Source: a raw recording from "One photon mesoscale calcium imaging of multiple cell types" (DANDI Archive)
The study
The collection holds one-photon widefield calcium imaging of the dorsal cortex of mice with GCaMP6 in one class of neuron: excitatory neurons, or PV, SOM or VIP inhibitory interneurons. Excitatory-line mice were imaged awake and under anaesthesia, interneuron lines awake, so that cortex-wide activity can be compared across brain states and cell types.

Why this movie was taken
It is one recording of many, from awake mouse SLC11 with GCaMP6 in excitatory neurons; the same mouse was also recorded anaesthetized. No stimulus or behaviour is recorded, and the clip was not chosen for what it shows. Both hemispheres are seen from above, nose up. Left: raw fluorescence at 470 nm excitation, vessels dark. Right: 470 nm dF/F minus 395 nm (largely calcium-insensitive) dF/F, each against the pixel's median in this clip, from -2.4% (black) to +4.6% (white); brighter means more calcium. Signals are pooled, not single cells. Imaging was 10 Hz per wavelength; 3 raw frames are averaged per movie frame, giving 200 frames over 0 to 59.7 s. The right panel is smoothed; there is no motion or bleaching correction. Vessel-shaped changes and flicker outside the brain are residual blood or movement signals. Spatial scale is not reliably recorded; the picture may be mirrored.

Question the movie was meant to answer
How does pooled excitatory-neuron calcium vary over time and across the two hemispheres in an awake mouse, if it varies at all?

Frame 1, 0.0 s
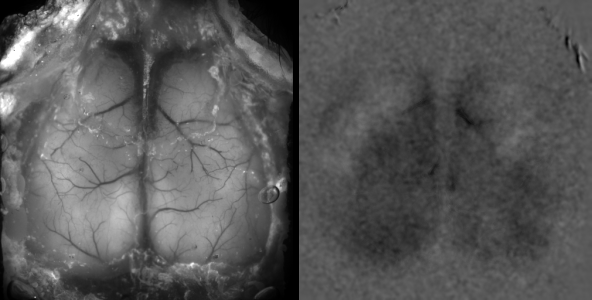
Two cortical hemispheres are in view through the cleared or thinned skull, separated by the dark midline sinus, with frontal and motor areas toward the nose, somatosensory areas at the sides, and visual and retrosplenial areas at the back. Excitatory neurons here carry GCaMP6. When they spike, calcium enters through voltage-gated channels and the sensor brightens within a fraction of a second, then fades more slowly. Each pixel pools many cell bodies, dendrites and axons, probably weighted toward the upper layers. In other work on awake mice, callosal connections and shared thalamic and neuromodulatory input make matching areas of the two hemispheres rise and fall together. With no stimulus or behaviour recorded, this clip probes such ongoing activity.

At the start, excitatory calcium across much of the parietal and posterior cortex sits slightly below its own median for the minute, darker than the surrounding non-brain tissue, so these neurons are probably in a relative lull. Anterolateral cortex, probably motor or anterior somatosensory, is near or slightly above its median on both sides. The pattern is roughly, not exactly, bilateral. The narrow dark streaks follow frontal and midline vessels, so they reflect residual blood or movement signal rather than neuronal silence. One frame cannot show whether activity is rising or falling.

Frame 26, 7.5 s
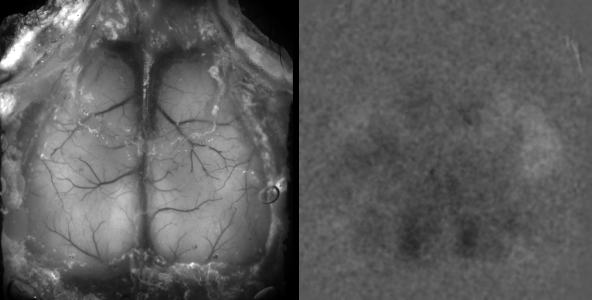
Excitatory neurons move through a series of weak, region-specific ups and downs, each reshaped within a second or so, rather than emerging steadily from the opening lull. By 1.2 s calcium is lowest in a mirrored pair of posteromedial areas, probably retrosplenial and medial visual cortex; at 1.8 s they are back at their medians while a lateral patch, probably barrel cortex, rises mainly in one hemisphere. Around 3.6 s the midline areas are low again while a patch in each posterolateral cortex, probably visual, rises. At 4.2-4.5 s it is the posteromedial pair that rises, to about 0.9% above median on both sides, and parietal and somatosensory areas follow briefly at 5.4 s, before posterior cortex falls more than 1% below median by 6.0 s. Matching timing at mirrored sites fits callosal coupling or shared thalamic and arousal input, though residual blood signal could contribute.

Lateral cortex, probably somatosensory, is less symmetric. A patch rises in one hemisphere at 6.3 s, the opposite side has the patch at 6.9 s, and at 7.5 s the first side is active again over a wider area. One-sided whisker, face or limb input could alternate like this, but behaviour was not recorded. The posteromedial pair is mildly low at 7.5 s, one phase of a rapid fluctuation rather than a standing quiet state.

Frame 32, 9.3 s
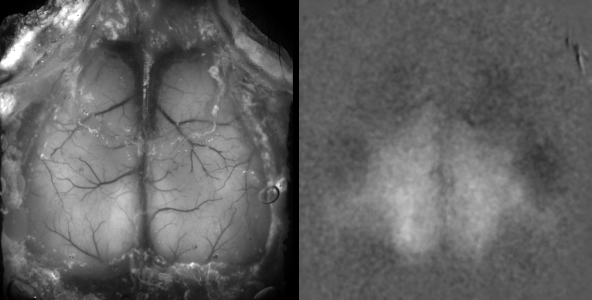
Excitatory neurons in the posteromedial cortex of both hemispheres swing from their deepest low so far to a strong shared rise within about 0.6 s. Lateral and anterolateral cortex, probably somatosensory and facial motor, brightens first: at 7.8 s the second hemisphere joins, so what was one-sided at 7.5 s becomes shared, though still unequal. That activity mostly fades as probable retrosplenial and visual areas sink, retrosplenial cortex reaching about 2% below median at 8.7 s. It is back near its median by 9.0 s, and by 9.3 s retrosplenial, medial visual and parietal cortex are well above it, while lateral patches are low on both sides.

Midline and lateral networks therefore trade places here, probably through shared thalamic or arousal drive with callosal coupling. The reversal is faster than typical blood responses, its broad shape does not follow vessels, and the uncorrected fluorescence makes the same swing, all favouring calcium. Streaks outside the brain also changed at 8.1 s, so a small movement may have accompanied it.

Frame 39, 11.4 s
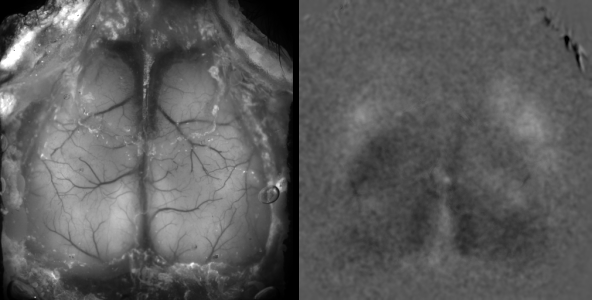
Excitatory activity moves from posteromedial to anterolateral cortex, in two posterior pulses followed by an outward shift. At 9.6 s probable retrosplenial and medial visual cortex falls sharply while parietal cortex stays above its median. By 9.9 s both hemispheres are raised again across parietal and posteromedial areas. So rapid a dip and rebound suggests brief synchronized volleys, although its speed near the sensor's decay limit means movement or imperfect blood subtraction could contribute.

The broad rise then weakens. Small lateral patches, probably higher visual or barrel-related cortex, stand out at 10.2 s, stronger in one hemisphere, and are nearly matched by 10.8 s. Anterolateral patches, probably face somatosensory or motor cortex, follow, and by 11.4 s they are raised on both sides, unequally, while posteromedial cortex is below its median.

This again looks like medial and lateral networks alternating. Streaks outside the brain strengthen from 10.2 s, so facial movement may accompany the shift. The bright midline strip follows the sinus and is probably blood or movement signal.

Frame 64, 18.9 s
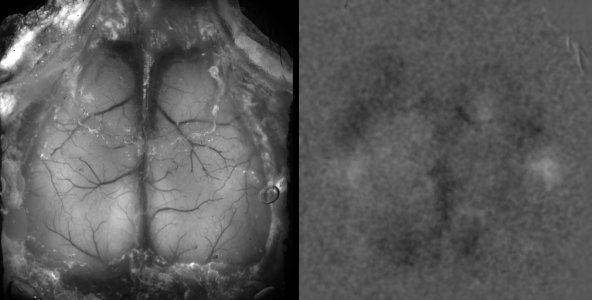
Excitatory neurons alternate between shared midline swings and small lateral events that the two hemispheres express unequally. Anterolateral activity fades by 11.7 s, returns in a mirrored pair at 12.3 s when the streaks outside the brain have gone, and fades again by 12.6 s, so it does not depend on the movement those streaks may mark. Probable retrosplenial cortex falls about 1.2-1.5% below median at 12.6 and 13.2 s, is near its median at 13.8 s, and is about 1% above it at 15.0 s in a broad bilateral rise that reaches parietal, visual and anterior cortex. Common thalamic or arousal drive probably recruits these areas together. By 15.9 s retrosplenial cortex has dropped to nearly 2% below median, almost as low as at 8.7 s.

One lateral patch, probably barrel or neighbouring sensory cortex, stays low during the 15.0 s rise, while the opposite patch is the one raised at 15.9 s. At 16.5 s the first is bright with a probable visual patch behind it, and at 17.7 s the opposite side is stronger again. Such switching argues against a fixed imaging or expression difference and suggests local or one-sided sensory input. At 18.6 s the lateral pair is nearly matched as retrosplenial cortex plunges again, so these sites can also be recruited together; by 18.9 s the opposite patch is again slightly stronger.

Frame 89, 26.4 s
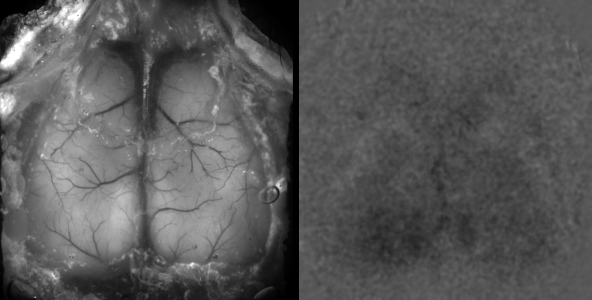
Excitatory neurons go through several distinct bilateral patterns, then return to a posterior lull. At 19.5 s anterolateral cortex, probably frontal and orofacial motor areas, rises strongly in a mirrored pair of bands, nearly vanishes at 19.8 s, and is strong again at 20.1-20.4 s, so these neurons fire in at least two brief volleys. Probable somatosensory cortex just behind is low at 20.1 s, more so in one hemisphere. The bands have largely faded by 21.3 s, when paired posterolateral patches, probably visual, are raised. Streaks outside the brain hardly change through the volleys, so the link to facial movement suggested earlier gains no support here.

By 22.5-22.8 s both visual patches and retrosplenial cortex are well below their medians. At 23.7 s paired medial frontal and anterolateral patches flare, strongest in one hemisphere's lateral patch, probably facial or whisker sensory cortex; 0.3 s later parietal, visual and retrosplenial areas are all elevated instead. Anterior or lateral sensory-motor firing may lead the posterior rise here, or common thalamic or arousal drive may reach the areas in sequence; frames 0.3 s apart cannot tell these apart. The posterior rise is gone by 25.2 s, and posterior cortex is low again at 26.4 s.

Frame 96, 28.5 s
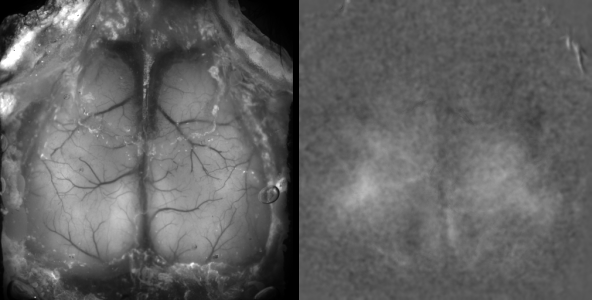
Excitatory neurons in parietal and probable posterior somatosensory cortex of both hemispheres rise together at the end of this interval, after two seconds of weak, lateral activity. The posterior lull narrows to retrosplenial cortex by 26.7 s, and at 27.0 s a small mirrored pair of lateral patches, probably barrel cortex, rises. By 27.6 s activity favours one anterolateral area, and after a near-flat moment at 27.9 s, the hemispheres differ at 28.2 s: that area is raised again, while the opposite side is raised more posteriorly, probably in visual cortex.

Within 0.3 s the two sides then match broadly, though one lateral patch is much the stronger. Common thalamic or arousal drive could override local differences this quickly, with callosal coupling aiding the match. Unlike earlier rebounds, retrosplenial and medial visual cortex join only weakly, at about 0.8% and 0.4% above their medians against 1.1-1.5% in parietal cortex, so shared rises do not always recruit the same areas equally. Streaks outside the brain and along the sinus also strengthen, so movement may accompany or slightly inflate the rise, but its broad shape favours calcium.

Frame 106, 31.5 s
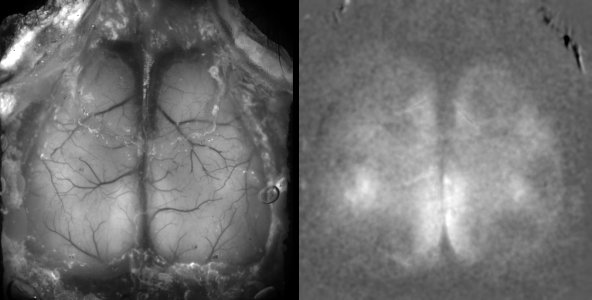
Excitatory neurons shift from the shared parietal rise to a posterior one, then recruit a broad bilateral network strongest along the midline and in lateral patches. Parietal activity persists through 29.7 s while retrosplenial cortex joins from 29.4 s and visual cortex rises, mainly in one hemisphere. At 30.0 s parietal activity has faded, visual and retrosplenial cortex stay raised, and mirrored frontal and lateral areas dip. Within 0.9 s those dips are gone and two lateral patches per hemisphere, probably somatosensory or higher visual, stand out.

By 31.5 s retrosplenial cortex is about 3.6% above its median, with medial frontal cortex (probably secondary motor or cingulate), parietal cortex and the unequal posterior lateral pair; visual cortex between them is only about 1% up. Retrosplenial and secondary motor cortex are reciprocally connected in mice [PMC12014379], so that loop may join common thalamic or arousal drive. Midline and lateral areas rising together weakens my earlier view that they simply alternate.

Streaks outside the brain reverse by 29.4 s and persist, so movement and arousal may contribute. The sinus brightens in the calcium-insensitive reference too, as a vessel losing blood would; draining veins of the sagittal sinus do this when mice start to run [PMC11931294]. The broad bands flanking it favour calcium.

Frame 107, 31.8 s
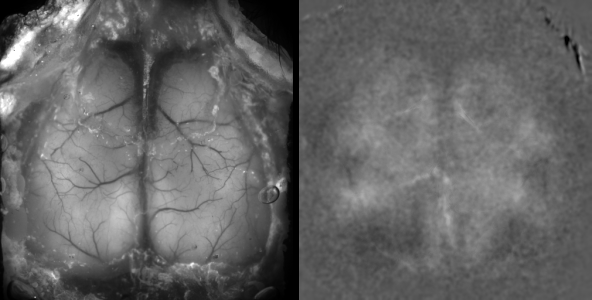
Excitatory neurons in retrosplenial cortex abruptly lose most of their shared burst. In 0.3 s the strong bands on both sides of the midline fall from about 3.6% to 1% above their median, while the neighbouring probable visual areas drop from about 1% above to slightly below theirs, in both hemispheres. Medial frontal cortex falls less, from about 1.7% to 1%, so it does not simply mirror the retrosplenial bands; a shared loop or common drive may be withdrawn unevenly. Local inhibition may help cut firing, but it is not measured here.

The posterior lateral patches, probably somatosensory or higher visual, more than halve yet stay raised on both sides, as do parietal and more anterior lateral cortex. Midline and lateral areas can therefore rise together but fall by different amounts, so they are probably only loosely coupled.

So fast a fall is near the sensor's decay limit, but the uncorrected fluorescence drops with it while the calcium-insensitive reference over retrosplenial cortex changes little, favouring a true calcium decline. The thin signal along the sinus and veins outlasts the broad bands, supporting a vascular or motion origin for it and a mostly neuronal one for the bands.

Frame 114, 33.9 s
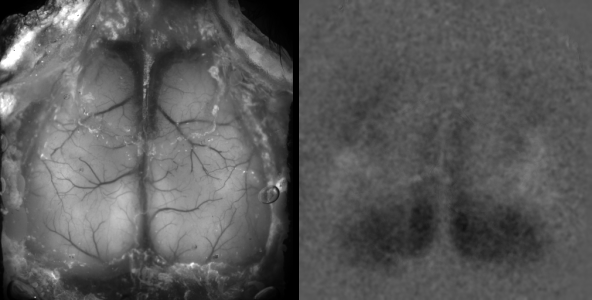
Excitatory neurons in posterior cortex swing between raised and suppressed states, ending in a shared lull centred on visual cortex. Retrosplenial cortex climbs back at 32.1 s while visual areas stay low, and by 32.4 s it is about 2% above its median with medial visual and parietal cortex joining. By 33.0 s retrosplenial and visual cortex are low on both sides; retrosplenial cortex recovers at 33.3 s and falls again by 33.9 s, when both visual areas are about 1.1% below their medians. Withdrawal of shared thalamic or arousal drive, perhaps with local inhibition, could silence them together. Such quick reversals might also be a faster rhythm that 0.3 s averaging blurs.

At 33.6 s the hemispheres differ: one keeps a narrow raised strip, probably at the retrosplenial-visual border, while anterolateral cortex dips more in the other. Lateral patches are mildly raised during the final lull, more clearly in one hemisphere. Streaks outside the brain have faded by then, and the sinus stays near its median, so the lull probably reflects calcium more than movement.

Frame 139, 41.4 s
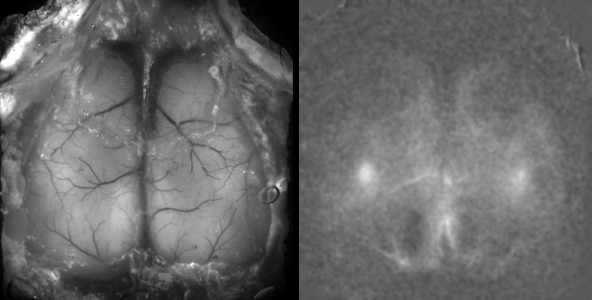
Excitatory neurons in retrosplenial cortex flip rapidly between low and raised states before the posterior lull lifts, and lateral areas then take over, ending with a focal, nearly mirrored burst, probably in barrel cortex. From 34.2 to 35.4 s retrosplenial cortex alternates frame by frame on both sides, about 1% below median at 34.5 and 35.1 s and about 1% above at 34.8 and 35.4 s. The uncorrected fluorescence alternates too while the calcium-insensitive reference stays smooth, so this is probably rhythmic firing; its true rate may be faster than 0.3 s frames can show. At 36.3 s posteromedial cortex is mildly raised, at 37.5 s a posterolateral, probably visual, pair is, and by 37.8 s most areas are near their medians.

A lateral pair, probably barrel cortex, is raised on both sides at 38.4 s. By 38.7-39.0 s one hemisphere's patch is much the stronger, with medial frontal patches on both sides, but by 40.2 s its anterolateral site is below median, and at 40.8 s a one-sided lateral patch returns. One-sided facial input or local inhibition could contribute.

The compact lateral pair at 41.4 s does not follow vessels, favouring calcium. Bilateral whisker input, common thalamic drive or callosal coupling could match the sides. Retrosplenial, parietal and medial frontal cortex rise more diffusely, while a medial posterior patch is low in one hemisphere. Signals along the sinus and veins strengthen too, so blood or movement may inflate the diffuse part.

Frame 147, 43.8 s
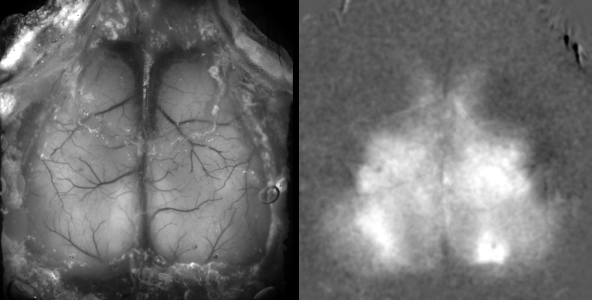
Excitatory neurons across parietal, somatosensory and visual cortex of both hemispheres surge together after two seconds of weaker, mixed activity. The probable barrel pair weakens by 41.7 s as posterior cortex dips on both sides, but it remains detectable through 42.9 s, mainly in one hemisphere. By 43.5 s calcium is high across both hemispheres, and at 43.8 s parts reach the top of the display range.

The rise is not uniform. A medial somatosensory-parietal area, possibly trunk or limb cortex, is active on both sides, stronger in one; visual cortex peaks posterolaterally on one side and more medially on the other. Medial frontal bands join but shrink by 43.8 s, and anterolateral cortex stays near or below its median. Common arousal or thalamic drive probably recruits these areas, with local input setting the differences.

Streaks outside the brain darken sharply, so a movement may accompany the surge. The sinus signal fades as the surge grows, confirming that the two are separable and favouring calcium for the broad rise.

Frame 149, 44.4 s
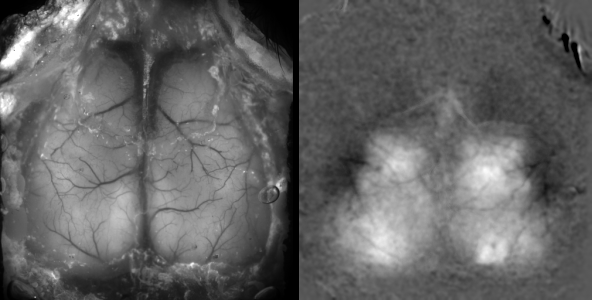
Excitatory neurons sustain the shared surge for about another 0.3 s, then the signal weakens into four centres: a somatosensory-parietal and a posterior, probably visual, focus in each hemisphere. At 44.1 s the stronger somatosensory-parietal focus is at its peak while medial frontal activity has already halved, so the areas do not peak together. By 44.4 s all four foci have dimmed but remain about 3% above their medians. Some of that persistence may be continuing firing, from recurrent excitation or sensory and thalamic input. It is not secure, because over the active cortex the uncorrected fluorescence has already fallen from about 1.4% above to 1.5% below median; the corrected signal stays high only because the calcium-insensitive reference has fallen further. Blood absorbs that shorter wavelength more strongly, so a growing blood volume could be over-corrected into an apparent plateau.

The hemispheres now look more alike, although the somatosensory-parietal focus stays stronger on the same side. Cortex lateral to these foci falls below its median on both sides; lateral inhibition could contribute, but dark vessel-shaped streaks there and across the active areas point partly to blood or movement. Streaks outside the brain also strengthen, so the mouse is probably moving, and vessel dilation after the surge may follow from the firing, the movement or both.

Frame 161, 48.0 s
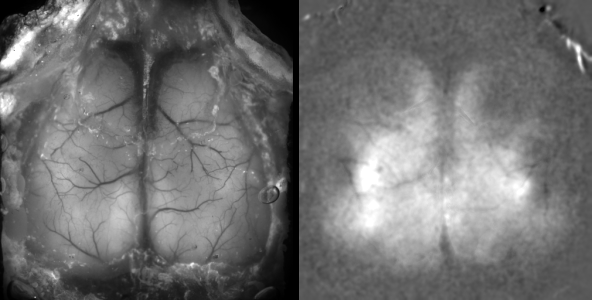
Excitatory neurons fire a second, visual-centred peak within the four-centre surge, then shift activity to lateral, retrosplenial and medial frontal areas. The visual foci sag to about 2% above median at 45.0 s, climb back to about 4% on both sides by 46.5 s, and collapse to 1.5% by 47.4 s; such a rebound needs renewed visual thalamic or recurrent drive rather than slow sensor decay. The somatosensory-parietal foci stay about 2-3% up throughout, but this plateau is less certain. The uncorrected fluorescence there is 3-5% below median at 45-46 s, so the plateau rests on the larger, roughly 6%, fall of the calcium-insensitive reference. Vessels crossing the active cortex and the sinus darken at 45.0-45.6 s, then fade; a delayed rise in blood volume after the surge could do this, as could movement.

A lateral patch, probably barrel cortex, brightens in one hemisphere from 46.5 s and stands out by 47.4 s, when retrosplenial cortex and paired medial frontal bands also emerge, again fitting their reciprocal loop. By 48.0 s lateral patches are strong on both sides, unequally, and the uncorrected fluorescence has risen back above its median, confirming a new wave of activity. The stronger side has switched from the earlier somatosensory-parietal bias. Streaks outside the brain reverse by 47.7 s, so a new movement, with whisker or body input and arousal, may drive this second wave.

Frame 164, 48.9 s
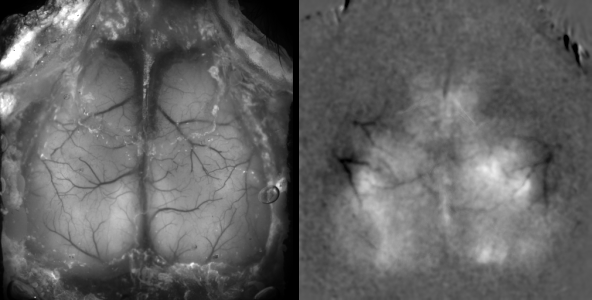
Excitatory neurons carry the second wave to a brief cortex-wide peak, then withdraw into unequal centres. At 48.3 s calcium is high across parietal, somatosensory, visual, retrosplenial and medial frontal cortex on both sides, fitting common arousal or thalamic drive. Within 0.3 s retrosplenial and parietal activity drops sharply. The brightest lateral patch, probably barrel cortex, also weakens, while a compact posterior focus, probably visual, outlasts the peak in the opposite hemisphere.

By 48.9 s that hemisphere also holds the stronger somatosensory-parietal centre, so the bias has returned to the side favoured in the first surge. Local recurrent excitation or one-sided body input could keep it active as shared drive fades.

Lateral vessels on both sides darken progressively from 48.3 to 48.9 s, after activity has risen, as in the first surge. This repetition strengthens the case for delayed blood-volume increase, but streaks outside the brain persist, so movement may contribute. Blood absorption may also exaggerate the lateral calcium decline.

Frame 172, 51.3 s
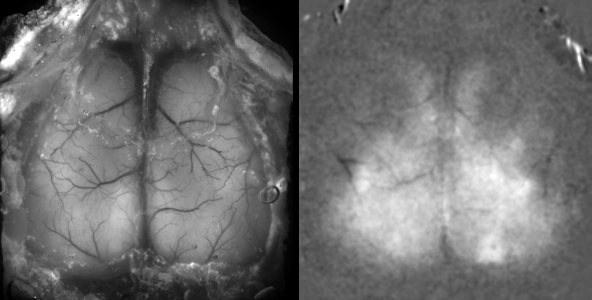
Excitatory neurons let the second wave subside only partly, then build a third shared surge from the back of the cortex. The unequal somatosensory-parietal pair stays strong at 49.2 s and weakens by 49.8 s, when retrosplenial cortex is near its median but visual areas remain raised. Visual and posterolateral cortex then strengthen on both sides by 50.1 s, and medial frontal bands are modestly raised by 50.4 s, both before retrosplenial cortex. By 51.0 s parietal and somatosensory areas have joined broadly, and by 51.3 s retrosplenial cortex is high too. This staged, second-long build-up suggests persistent posterior activity amplified by common thalamic or arousal drive. Retrosplenial cortex joins last, so its loop with frontal cortex may strengthen the surge but probably does not start it. The uncorrected fluorescence climbs by more than 4% over the same second, which supports a real calcium rise.

Lateral vessels and surrounding cortex darken most at 49.2-49.8 s, about a second after the 48.3 s peak, then recover, which further fits delayed blood-volume increase; local inhibition may add to the dip. Streaks outside the brain reverse by 51.3 s, after the posterior rise began, so that movement change probably accompanies the surge rather than creating it.

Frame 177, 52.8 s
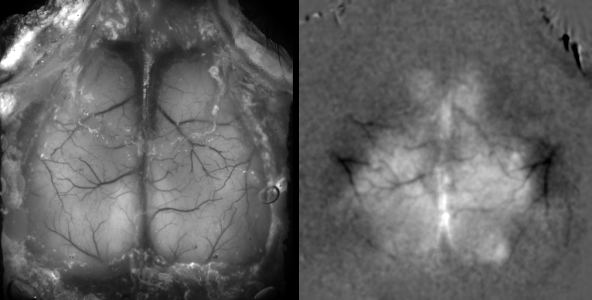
Excitatory neurons bring the third surge to its peak at 51.6 s, then lose its strongest visual centres quickly while somatosensory-parietal and medial frontal activity persists. A compact posterolateral focus, probably higher visual cortex, flares in one hemisphere without an equal partner, while a more posteromedial visual focus is strong opposite. Mirrored lateral patches, probably barrel cortex, are also high. Shared arousal or thalamic drive probably recruits these areas, with local recurrent excitation or one-sided input adding the focal differences. The uncorrected fluorescence also peaks at 51.6 s, so the rise is probably real calcium.

By 52.2 s both visual foci have largely dissolved, but medial frontal bands are at their highest, about 3% above median, so frontal cortex peaks some 0.6 s after visual cortex. The decline then slows to a nearly balanced somatosensory-parietal pair. One visual focus holds up better than its partner at 52.8 s, so firing there has not simply ended.

Lateral vessels darken progressively from 51.9 s, a third delayed response. Streaks outside the brain keep strengthening over the same second, so increased blood volume and continuing movement cannot be separated here; a moving, aroused mouse could show both. The sinus instead brightens at both wavelengths by 52.2 s, which is not calcium and fits the blood loss from draining veins seen when mice run [PMC11931294].

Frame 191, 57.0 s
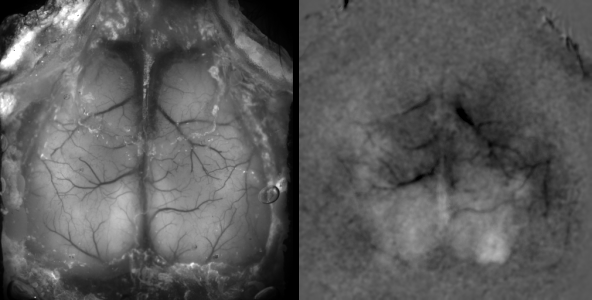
Excitatory neurons let the third surge taper over about two seconds, then start a fourth, posterior rise from paired visual areas. Somatosensory-parietal signal fades gradually on both sides, staying stronger in one hemisphere through 54.9 s. This may be tapering drive, but the uncorrected fluorescence there is already 4-5% below median and the residue rests on a slightly larger fall of the calcium-insensitive reference, so blood over-correction could create it. At 55.2 s visual cortex brightens within one frame on both sides, as a narrow band in one hemisphere and a compact focus in the other, at the site that outlasted its partner at 52.8 s. The uncorrected fluorescence rises too, so this is probably calcium.

The visual rise sags at 55.8 s and peaks again at 56.4 s, higher than before, spreading across visual, retrosplenial and posterior parietal cortex. Medial frontal bands and one somatosensory-parietal area rise briefly at 56.1 s, just before this second peak. Local recurrent excitation or visual thalamic input may therefore add to common drive.

By 57.0 s this activity has weakened, though the compact focus persists. Medial frontal and somatosensory-parietal cortex are now below median, but dark vessels cross them, including frontal veins that were partly bright at 55.5 s. Streaks outside the brain change simultaneously, so movement or blood absorption probably exaggerates this anterior dip.

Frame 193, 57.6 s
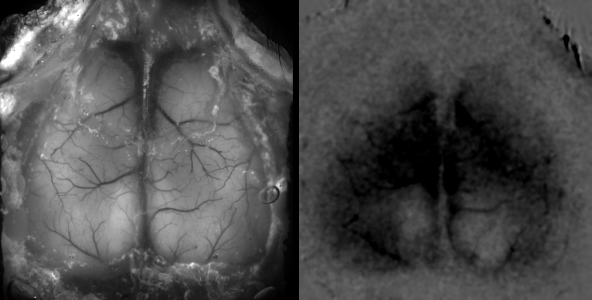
Excitatory neurons in both hemispheres end the fourth rise as a broad signal loss spreads from medial frontal and somatosensory-parietal cortex, where tissue between the vessels reaches the bottom of the display range by 57.6 s. The compact visual focus holds through 57.3 s, after the opposite visual area has faded, then dissolves within 0.3 s. Medial visual islands settle near or slightly below their medians while surrounding visual cortex drops further, to almost 2% below in one hemisphere, so remaining firing in the islands may partly offset the general fall.

Loss of shared arousal or thalamic drive, with local inhibition, could produce such a bilateral lull. The uncorrected fluorescence in somatosensory-parietal cortex falls to about 10% below its median, more than the calcium-insensitive reference does, which favours a real loss of calcium. Yet the reference itself falls by about 2% in the same second, the trough is deepest where dark vessels already stood out at 57.0 s, and about 14 s of repeated surges came before, so increased blood volume in tissue capillaries as well as larger vessels probably adds to it. Streaks outside the brain strengthen at 57.3 s, so movement may contribute too. The depth of this trough therefore cannot be read as neuronal silence alone.

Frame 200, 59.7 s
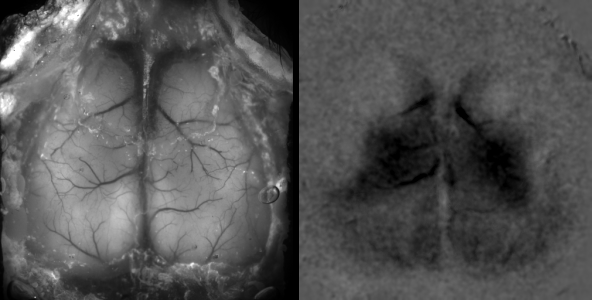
Excitatory neurons sink further into the shared lull, then recover unevenly, leaving a mirrored somatosensory-parietal pair depressed. At 57.9 s the signal is at its lowest through somatosensory-parietal and retrosplenial cortex, medial frontal cortex is still low, and the visual islands fade too. Retrosplenial and visual areas recover partly and lie within about 1% of their medians by 58.8 s, so some common drive has probably returned.

The somatosensory-parietal pair lightens as well, but is again about 2% below median at 59.7 s as visual cortex slips slightly. These sites were among the strongest in the repeated surges, so local inhibition or adaptation could hold firing down. Blood contributes, since frontal and parietal veins stay dark. It is probably not the whole cause, because the calcium-insensitive reference over the pair has recovered by more than half, to about 3% below median, a level at which the same cortex was well above its median during the surges. Streaks outside the brain fade by 58.8 s, making movement a weaker explanation for the persistent dip.

Over this minute, pooled excitatory calcium varied from fractions of a second to several seconds, often bilaterally but with unequal, switching local activity. Neither its drivers nor the behaviour behind them were measured.

